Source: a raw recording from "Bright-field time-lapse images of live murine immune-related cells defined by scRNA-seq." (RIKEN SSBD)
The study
The depositors filmed single live mouse cells in bright field, then isolated each with an automated cell picker and profiled it by single-cell RNA sequencing, which gave its type. One set covers three cell lines (T cell, leukemia, hematopoietic progenitor), the other primary blood cells (CD4+ T, CD8+ T and B cells).

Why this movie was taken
It is one of many recordings in a collection pairing live-cell images with sequencing-defined types, and was not chosen for any event. It shows one cell assigned to the hematopoietic progenitor line; the three lines were imaged as a mixture (inferred from the file name). Greyscale transmitted light, Nikon Ti2-E, 20x objective, one focal plane, no fluorescent marker; brightness is optical contrast and depends on focus. 30 frames, 1 min apart, 0 to 29 min. The field is a 32 x 32 µm crop, enlarged 4x from 100 x 100 pixels (0.08 µm per pixel as shown), so fine detail is limited. The crop appears to be re-centred on the cell in each frame, so travel cannot be read. No treatment is recorded; medium, temperature and substrate are unknown.

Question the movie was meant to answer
What do the outline, size and internal texture of this cell look like, and do they change over 29 min?

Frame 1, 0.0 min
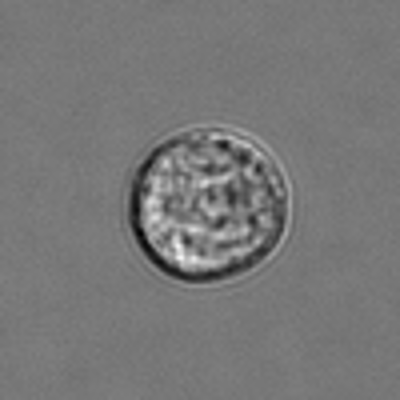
The cell is a mouse hematopoietic progenitor, an immature blood-forming cell from a cultured line, and it is resting as a near-sphere about 12 to 13 µm across. Progenitors of this kind normally grow in suspension or loosely attached. A contractile actomyosin cortex under the membrane pulls against internal pressure and keeps them round, and they can polarise, put out protrusions or bleb when that cortex is locally remodelled or weakened. Inside, a large nucleus usually fills much of the cell, with mitochondria, vesicles and other organelles packed into the remaining cytoplasm.

Here the margin is smooth and unbroken, with no bleb, uropod, lamellipodium or cleavage furrow, so the cortex appears to be under fairly even tension. The heavier dark rim on one side is probably optical rather than a thicker cortex. The interior is coarsely mottled throughout, as expected of organelles and chromatin differing in refractive index, but no nuclear border can be traced, so neither nuclear shape nor cell-cycle stage can be read. The intact outline and rich texture suggest a living cell, without proving it.

With no treatment recorded, the next 29 minutes test whether this unstimulated cell holds its shape and size, and how much its contents rearrange.

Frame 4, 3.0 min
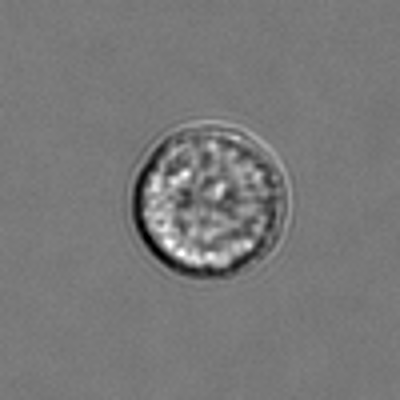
The progenitor holds its round form while it appears to travel and its contents shift from one minute to the next. Measured against the still background, it moves about 9.5 µm in the first minute and roughly 3 µm in each of the next two, in a broadly constant direction; a stage shift would look the same so far. Its diameter stays near 12 to 13 µm and the margin puts out no bleb or protrusion, so cortical tension and cell volume appear balanced. Migrating leukocytes normally carry a lamellipodium in front and a uropod behind (PMC2808253), so drifting or rolling fits this round cell better than crawling. The slight flattening along one flank at the start has evened out, a change too small to call a shape response.

Inside, hardly any granule or dark patch can be followed across a one-minute gap. Rolling without slipping over the first step would turn the cell by nearly 90°, so rolling may explain much of the turnover. In other living cells, motors carry vesicles and mitochondria along microtubules, and actomyosin activity jostles the rest; that probably contributes, as could a small focus shift. The bright grains now gathered under one margin could be vesicles or lipid droplets, or just sharper focus there.

The dark rim stays on the same side while the interior changes, which supports its optical origin.

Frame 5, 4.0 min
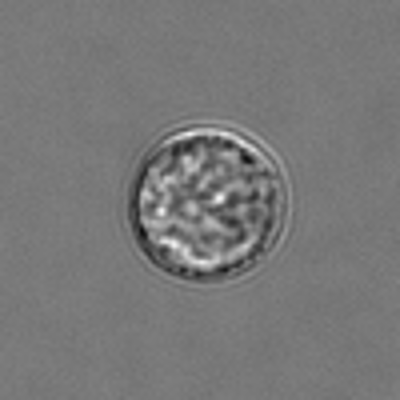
The progenitor pauses this minute, moving only about 0.2 µm against the background, and keeps its spherical shape and its 12 to 13 µm diameter, so neither its cortex nor its volume has visibly responded. The rim, however, has changed all round at once: the heavy dark edge has thinned, a bright crescent has appeared on the opposite margin, and the outline has not moved. A cortex rebuilding itself that broadly would probably disturb the outline, so a small shift of the cell relative to the focal plane is likelier.

The same shift could explain why the separate bright grains under one margin now look like a continuous band, which weakens the case for a cluster of vesicles or lipid droplets there. Most of the interior again cannot be matched by eye, but one bright granule near the centre is probably the same in both frames, displaced by only about half a micrometre. Together with the pause, this suggests that the cell rolled little, so some of the remaining change is probably organelles being jostled or transported.

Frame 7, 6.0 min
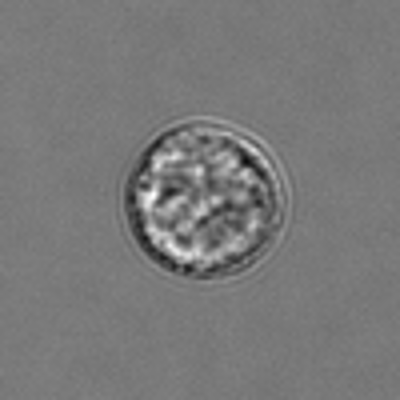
The progenitor moves on again after its pause, by about 2 µm in the first minute and 4 µm in the second against the background, while holding its volume and round shape. The diameter is still 12 to 13 µm and no bleb or protrusion forms, so nothing suggests that cortical tension has failed locally or that the cell has begun to polarise. The dark rim has thickened again and the opposite bright crescent has narrowed to one shoulder, a reversal that fits small changes in focus or tilt better than cortical remodelling.

A bright band persists just inside the lower margin through both minutes, although its grains change. It could be organelle-rich cytoplasm squeezed between a large nucleus and the cortex, but it runs beside the dark rim and may be only an edge effect. The rest of the mottling is largely replaced each minute, probably through organelle movement, focus shift and some rolling: travel of this length without slipping would turn the cell by about 50°. The central granule can no longer be followed reliably, which fits a cell that is moving again rather than paused.

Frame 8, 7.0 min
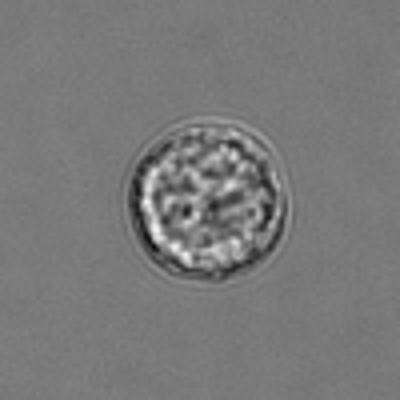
The progenitor stays round and 12 to 13 µm across, so volume and overall cortical tension hold while its contents rearrange again. The margin is slightly less even: a tiny nub, well under a micrometre, sits on the lower edge. It could be a microvillus, a small membrane fold or an incipient bleb, but one frame cannot separate these from an organelle near the edge, and only growth or persistence would make it an event.

On the right flank, a paler strip about a micrometre wide lies between the margin and a dark inner arc. It may be organelle-poor cortical cytoplasm, where an actin meshwork commonly excludes larger organelles, although a similar fringe lay further up that side a minute ago and defocus could also produce it.

The bright inner band now runs smoothly up the left flank, closely following the dark rim, which favours an edge effect there; its grainier lower part could still include organelles. A dark central streak may have persisted, shifted by 1 to 2 µm, but the match is uncertain.

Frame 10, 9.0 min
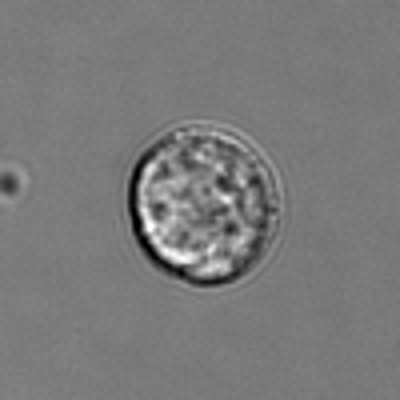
The progenitor has departed slightly from a sphere for the first time. It was still round at 8 min, but by 9 min it is about 13 µm long and just under 12 µm wide, with a flatter lower-left flank and a shallow bulge at the lower pole. A small notch marks where the bulge begins, and the bright inner band breaks there too, so a change in the cell's surface is likelier than focus alone. The cortex may have slackened locally or contracted alongside, pushing cytoplasm outward. An already uneven cell turning would look similar, and the cell is still travelling, by about 6 µm and then 3 µm in these two minutes, enough for it to roll appreciably. The bulge contains textured material, unlike a fresh, clear bleb, and one frame cannot show whether it will grow or retract.

The nub seen at 7 min was gone a minute later, so it was not a growing bleb. The centre now looks finer-textured, with dark granules around it. That could be the nucleus amid organelles, but no border confirms it.

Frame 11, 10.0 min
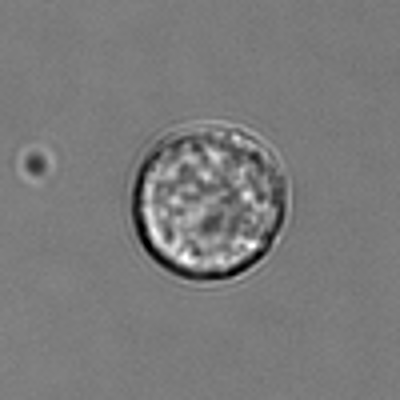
The progenitor has returned to a near-sphere about 12 to 12.5 µm across, so the departure from roundness at 9 min was brief. The lower bulge and its notch are gone, the flank beside them is convex again, and the inner bright band no longer has the step where the bulge began. If the bulge was real, the cortex probably regained even tension within a minute and drew the cytoplasm back. In other cells, blebs typically retract over a minute or two as actin and myosin reassemble beneath the membrane. An uneven cell turning its bulge out of profile would look the same, so retraction is not established. Either way, no sustained protrusion or polarity followed.

The finer-textured centre has not persisted: coarse mottling and a dark patch now occupy it, which weakens the suggestion that it was the nucleus. The heavy rim now reaches farther up the lower-right flank, so a change in tilt or focus probably contributes to the altered interior as well as organelle movement.

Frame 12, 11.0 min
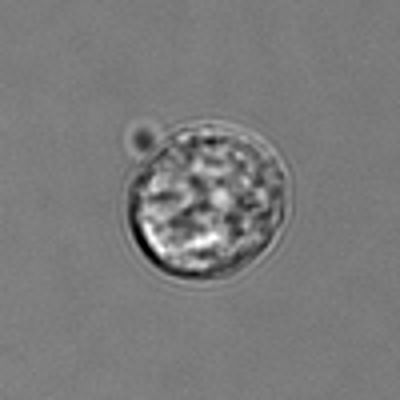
The progenitor has travelled about 9 µm this minute and has become slightly uneven again. Its flanks have flattened beside the small neighbouring body and on the opposite side, leaving it roughly 13 µm long and just under 12 µm wide. As at 9 min, the cortex may have tightened locally or the cell may have turned; rolling without slipping over this distance would turn it by more than 80°. Only persistence would suggest polarisation. It shows no clear bleb or pseudopod.

The small body was separate a minute ago and now lies against or just beyond the upper-left margin, so the cell did not bud it off. It is probably debris or a shed vesicle. The body keeps its place against the background, so it was the cell that came to it rather than debris drifting in; a stage shift would have carried both together. Contact is unproven since they may lie at different heights, and overlapping halos could exaggerate the flattening there.

Inside, larger patches have replaced the finer mottling, including a pale spot about 1.5 µm wide near the centre. This could be a vacuole or droplet, but the heavy rim has also shrunk toward the lower left, so rolling and tilt or focus probably contribute.

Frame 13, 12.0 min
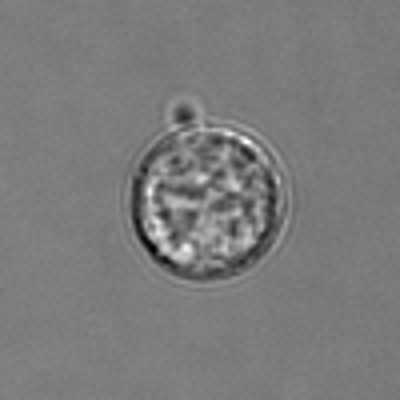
The progenitor has rounded up again, to about 12 to 12.5 µm across, so the flattening at 11 min did not persist or lead to polarisation. Its cortex may have evened out its tension, or the cell may have turned. No bleb or pseudopod forms.

The cell has moved a further 3.5 µm or so, slipping past the small body, which stays still against the background. The body therefore now lies about 30° farther round the upper margin, still roughly 7 µm from the cell's centre. It is not being carried on the surface of a rolling cell, although a brief touch remains possible. The margin beside it shows no clear dent. Interior features cannot be matched well enough to show whether the cell rolled or slid past.

The central pale spot is gone, which weakens the vacuole or droplet reading, and a bright clump now lies near the lower-left margin. A dark inner arc with a paler fringe has returned on the right flank as the rim changed more widely, favouring tilt or focus over a cortical layer.

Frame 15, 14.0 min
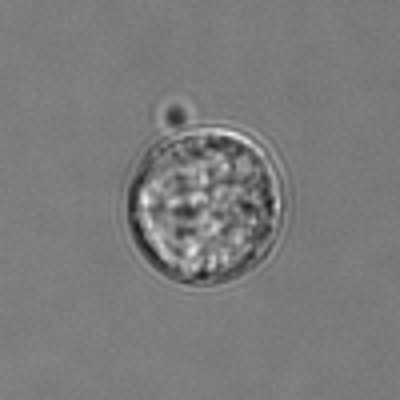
The progenitor has almost stopped: it moves only about 0.3 µm in each of these two minutes. It keeps its rounded shape and its 12 to 12.5 µm diameter, with no bleb or pseudopod, so its volume and overall cortical tension still appear balanced. The upper-left flank is slightly straighter at 14 min, but the change is no larger than earlier fluctuations.

The small body, still fixed against the background, therefore stays about 7.5 µm from the cell's centre. The cell may be held by a weak bond to the body or to the substrate, or whatever was moving it may have eased; it also paused at 3 to 4 min with no body in view, so contact need not be the cause.

With the cell still, more of the interior can be matched between 12 and 13 min than during most of its travel, and it fits a turn of less than 10°. The bright clump near the lower-left margin may also have persisted, moving inward by about 1 µm as it dimmed. It could be a vesicle cluster or lipid droplet. Much of the neighbouring texture still changes, so organelles probably moved independently. The upper bright crescent, however, broadens at 13 min and then shrinks, so tilt or focus probably contributes too.

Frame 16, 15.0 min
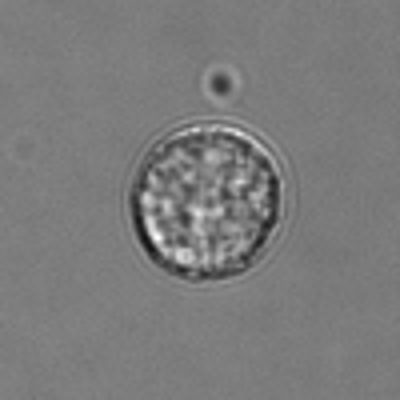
The progenitor sets off again, moving about 4 µm away from the small body and leaving a gap of roughly 2.5 µm. It stays close to round, about 12 µm wide and 12.5 µm long, so volume and overall cortical tension still look balanced. The upper-left flank, slightly straight while the small body lay beside it, is now evenly curved. A small angle has appeared on the lower-right flank above a flatter stretch. It could be a local cortical fold or contraction, but it is no larger than earlier fluctuations.

The small body again holds its place against the background. It was therefore stationary material that the cell moved past, paused beside and left. A weak bond that formed and broke would fit the pause, but the clean separation leaves no sign of a tether, and the cell could equally have stopped there by chance.

A bright patch about 1.5 µm wide near the lower-left margin may be the clump seen at 14 min, displaced outward by about 1 µm. Its changed form makes the match doubtful, and most other texture is again replaced.

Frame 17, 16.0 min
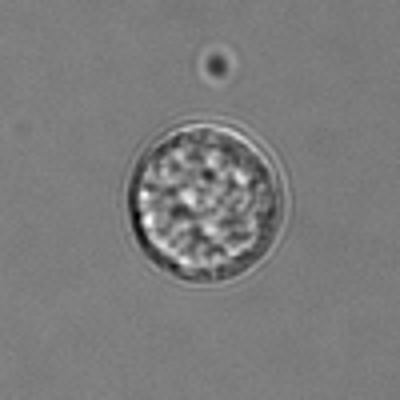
The progenitor is round again, about 12 to 12.5 µm across. The angle on its lower-right flank has smoothed out, so it was not a lasting fold or contraction, and no bleb or pseudopod replaces it.

It has moved on by about 1.5 to 2 µm in a new direction, so the small body now lies about 4 µm from the margin. A fainter, out-of-focus body farther away falls behind by nearly the same distance, about 1.5 µm. Both bodies keep their places against the background, so the cell is moving past stationary material rather than watching debris carried by on a current. Whether it crawls, rolls or is pushed is not shown, but the round outline gives no sign of a crawling polarity.

A grey crescent about 1 µm wide now separates the lower-right margin from the mottled interior. It could be organelle-poor cortical cytoplasm, but similar fringes have come and gone with focus. Bright granules near the left margin and on the right may persist with shifts of roughly 1 µm or less, but most other texture has changed, so they say little about rolling.

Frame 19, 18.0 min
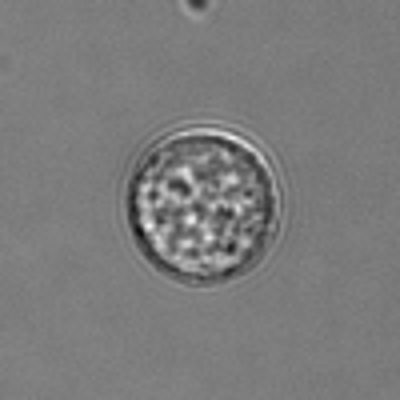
The progenitor stays round, about 12 to 12.5 µm across, while continuing to travel. The small body and the fainter one fall behind by nearly identical amounts, about 2 µm in the first minute and 3.5 µm in the second. The two bodies, at different focal heights, keep their spacing and their places against the background, so they are stationary and the cell is moving. With no lamellipodium or uropod resolved, passive drift or rolling is at least as likely as crawling. Rolling without slipping over that distance would turn the cell roughly 50°, enough to explain much of the texture turnover.

At 17 min, granular material reaches the right margin beyond the dark inner arc, and a narrower fringe remains there at 18 min. That weakens the 16 min suggestion of an organelle-poor cortical layer, at least on that flank; the fringe may instead be tilt or a shallow surface fold. A bright central granule may persist, shifting by about 1 µm per minute, but the match is uncertain.

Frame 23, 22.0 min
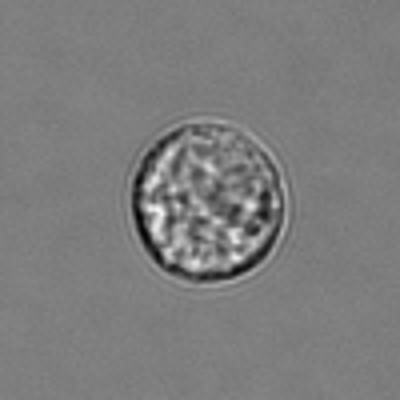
The progenitor shows its most distinct local surface change so far, then loses it. At 19 min a smooth, granule-poor cap about 5 µm long and up to 2 µm deep occupies the lower-right margin, with a sharp boundary against the granular cytoplasm. By 20 min it is a narrow, creased strip, and by 21 min it is gone. This revives the organelle-poor cortical zone that the 18 min note had downgraded. A shallow bleb is a plausible cause: in other cells, blebs expand within 10 to 30 seconds and are retracted over 1 to 2 minutes as a cortex reforms beneath the membrane (PMC4632591). The cap barely projects, however, so a surface fold or tilt remains possible, and a rolling cell could carry the cap out of profile.

The cell is slightly lopsided at 21 min, then nearly round and 12 to 13 µm across at 22 min, so volume appears maintained and no polarity lasts.

The cell reverses course through 20 min, coming back about 4 µm toward the two stationary bodies, then heads off another way by about 7.5 µm to 21 min and 9 µm to 22 min, leaving both behind. The heavy dark rim stays on the same side through the reversal, so it does not mark a front or rear. A round cell that turns back without building a new front is more likely being pushed or rolled than crawling.

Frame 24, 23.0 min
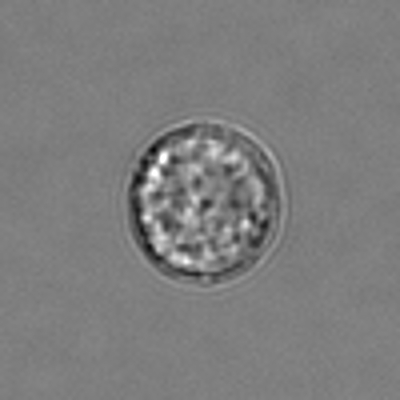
The progenitor makes its longest move so far, about 14 µm in one minute, more than its own diameter. It keeps its near-round form and its size, about 12 to 13 µm across, with no leading edge or uropod, so being pushed or rolled is likelier than crawling. Its granular contents now sit inside a paler, granule-poor zone. This zone runs around most of the margin, about 1 to 1.5 µm wide along the top, right and bottom and narrowest on the left. Organelle-poor cortical cytoplasm, or membrane lifted off the cortex over a broad area, could produce it. The cell does not measurably swell, however, and the heavy dark rim thins at the same time, so a focus shift that shows the edge differently is at least as likely. Unlike the local cap at 19 min, this zone is too widespread to suggest a single bleb, and faint grain and lines within it argue against clear fluid alone.

Dark granules with a bright neighbour lie near the right margin, much as a similar group did a minute ago. They resemble each other no more closely than unrelated granules do, and rolling over this distance would have replaced the view, so they should not be taken as the same cluster.

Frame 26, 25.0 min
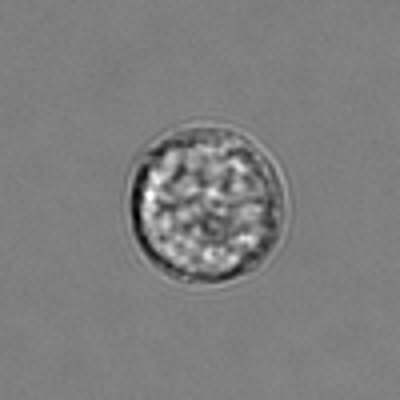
The progenitor keeps its volume and near-round form, about 12 to 13 µm across, while it travels about 2.5 µm and then 8.5 µm and the boundary between granular cytoplasm and margin is redrawn each minute. At 24 min granules reach the margin along the top and bottom, so the broad granule-poor zone of 23 min lasted about a minute there. That weakens the idea of a stable organelle-free cortical layer. A narrow fringe survives on the right flank, and the lower-left flank flattens briefly, then rounds out.

By 25 min a new granule-poor cap, roughly 7 µm long and 1 to 1.5 µm deep, lies along the top. The dark rim breaks and steps inward at the cap's left end, which suggests a local surface feature like that at 19 min. Membrane may have lifted off the cortex as a shallow bleb, or the surface may have folded. The cap barely projects and holds faint texture, however, and the rim thickens on the left at the same time, so tilt or focus could still account for it. The feature could also have been present already and rolled into profile, since 8.5 µm of travel without slipping would turn the cell by nearly 80°.

Most interior texture is again replaced, so organelle transport cannot be separated from turning of the cell.

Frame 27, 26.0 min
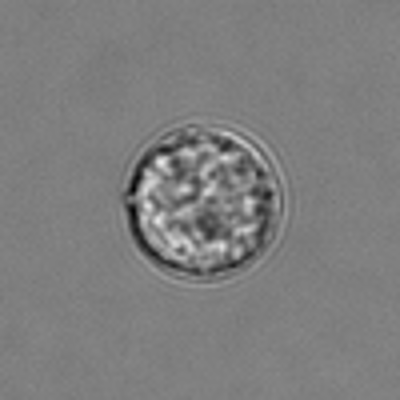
The progenitor pauses, moving only about 0.2 µm this minute, and keeps its near-round form and its diameter of 12 to 12.5 µm while its surface changes in small patches. Dark granules now break up the granule-poor cap along the top, leaving a shallow uneven remnant at its left end. Because the cell hardly moved, rolling is an unlikely cause; a shallow bleb retracting as actomyosin reassembles could do this. A bright crescent has appeared beside it on the upper-right margin, so focus may contribute.

On the left flank, the dark rim is interrupted by a tiny nick with a point projecting about half a micrometre. It could be a membrane fold, a microvillus or a particle touching the surface, and only persistence would tell.

Inside, the granular pattern carries over better than in any earlier minute, with most of it shifted by less than 1 µm and turned by only about 5°. The cell therefore rolled little, and the nick is unlikely to be the earlier rim step, about 4 µm away, carried round by rotation. That the texture persists when the cell stops suggests that much of its usual turnover comes from rolling; the remaining change is probably organelle movement and focus.

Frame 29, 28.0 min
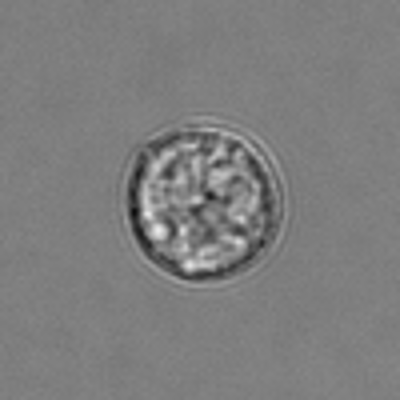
The progenitor starts to move again, by about 1.5 µm and then 3.5 µm, and keeps its near-round form and its 12 to 12.5 µm diameter, so volume and overall cortical tension remain balanced as small surface irregularities come and go. The nick on the left flank is gone by 27 min, after little movement of the cell, so it was not a growing protrusion. By 28 min the dark rim is interrupted again, about 4 to 5 µm farther up that side. This could be a new membrane fold or the old one carried round as the cell turned, but no intermediate position links them. The uneven remnant of the top cap is no longer distinct, which fits a shallow bleb settling, though the bright crescent over it at 27 min makes focus an alternative.

Inside, part of the texture still carries over to 27 min, but almost none can be matched from 27 to 28 min. A compact bright body about 1.3 µm across stands out near the lower-left margin at 28 min. It could be a lipid droplet or vesicle, perhaps from the bright patch about 1 µm away at 27 min. The surrounding texture turns finer, then coarser, so focus or rolling probably adds to organelle movement.

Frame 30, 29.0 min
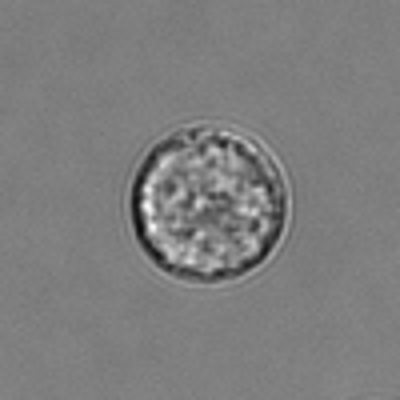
The progenitor ends as it began, a near-sphere about 12 to 12.5 µm across, having travelled a further 5 µm this minute. The rim break on its upper left is gone, and a similar uneven break now lies about 4 µm farther round, at the top. A fold carried by a turning cell would look like this, but the interior argues against it: the texture that can be matched fits a turn of only about 15° in the opposite direction. A new fold, or a different one brought into profile, is therefore likelier. The compact bright body near the lower-left margin is also gone, and the bright grains farther round cannot be shown to be the same object. The finer grain and the firmer left and lower rim suggest a focus shift too, so the bright body's identity stays open.

Over 29 minutes the cell sustained no swelling, division, polarity or protrusion, so its volume and overall cortical tension probably stayed balanced. It nevertheless travelled: measured against the background it covered about 118 µm in fits and starts, ending about 97 µm from its start, a mean of 4 µm per minute. Its surface irregularities lasted only a minute or two. Its contents changed least when it paused, so rolling probably drives much of their turnover, with organelle transport and focus adding the rest.

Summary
This hematopoietic progenitor, an immature blood-forming cell from a cultured mouse line, spent 29 minutes as a near-sphere 12 to 13 µm across. In cells of this kind, a contractile actomyosin cortex balances internal pressure and keeps the cell round. The steady size and shape suggest that this balance held, although tension was not measured.

The cell did not stay in place. Although the view follows it, the background shows that it covered about 118 µm, ending about 97 µm from its start: 4 µm per minute on average, up to 14 µm between 22 and 23 min, with pauses at 3 to 4, 12 to 14 and 25 to 26 min. It passed a small stationary body, lay against or just beyond it from 11 to 14 min, and had left it by 15 min. No front or uropod formed, so being pushed or rolled is likelier than crawling.

Changes of shape were small and brief. The cell lengthened slightly, with a shallow lower bulge at 9 min, and was nearly round by 10 min; it was uneven again at 11 min and round at 12 min. Granule-poor caps appeared at the margin at 19 and 25 min. The first had gone by 21 min, while the second was breaking up at 26 min. The granular interior was largely rearranged between most frames but persisted better when the cell paused. The cell showed no division, sustained polarity or lasting protrusion.

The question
The movie answers the question partly. It is clear about outline and size: the cell is nearly round and 12 to 13 µm across throughout, with the clearest departures, about 13 by 12 µm, at 9 and 11 min. The texture is coarsely granular throughout, and its pattern changes almost every minute. The less the cell moved in a minute, the more of its texture carried over, and the best match, at 25 to 26 min, came during a pause. Rolling therefore probably explains much of the turnover, with organelle movement and focus adding to it; their shares are unresolved. The broad granule-poor margin at 23 min and the repeated changes in the rim probably include focus or tilt effects. No nuclear border can be traced, so nuclear shape and cell-cycle stage remain unknown.

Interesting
1. Granule-poor caps appeared at two places on the margin, at 19 and 25 min, and faded within one to two minutes. They could be shallow blebs, which in other cells retract over 1 to 2 minutes (PMC4632591). Confidence is low to moderate, since they barely project and a rolling cell could bring a fold into view. The second cap broke up while the cell was paused, which argues against rolling there. Membrane and F-actin labels imaged every few seconds, with and without a myosin inhibitor, would test this.

2. Rim breaks on the left at 26 min, upper left at 28 min and top at 29 min look like one fold carried round, but probably are not: from 28 to 29 min the interior fits a turn of about 15° the opposite way. Confidence is low to moderate, because few features match. Surface-bound beads and fast z-stacks would separate rolling from new folds and from organelle transport.

3. The cell moved while staying round. Two outside bodies at different focal heights kept their spacing and stayed still against the background from 15 to 21 min, so it was the cell that moved, with high confidence. Its path was mostly one way, with a brief reversal from 18 to 20 min. Migrating leukocytes are normally polarised (PMC2808253), so a current or rolling, interrupted by weak sticking, is likelier than crawling, with moderate confidence. Another cell of this line in the same collection kept an irregular, lobed outline yet ended within about 3 µm of its start, so shape and travel need not go together. Uncropped movies showing whether neighbouring cells move together, and adhesive against non-adhesive dishes, would test this.

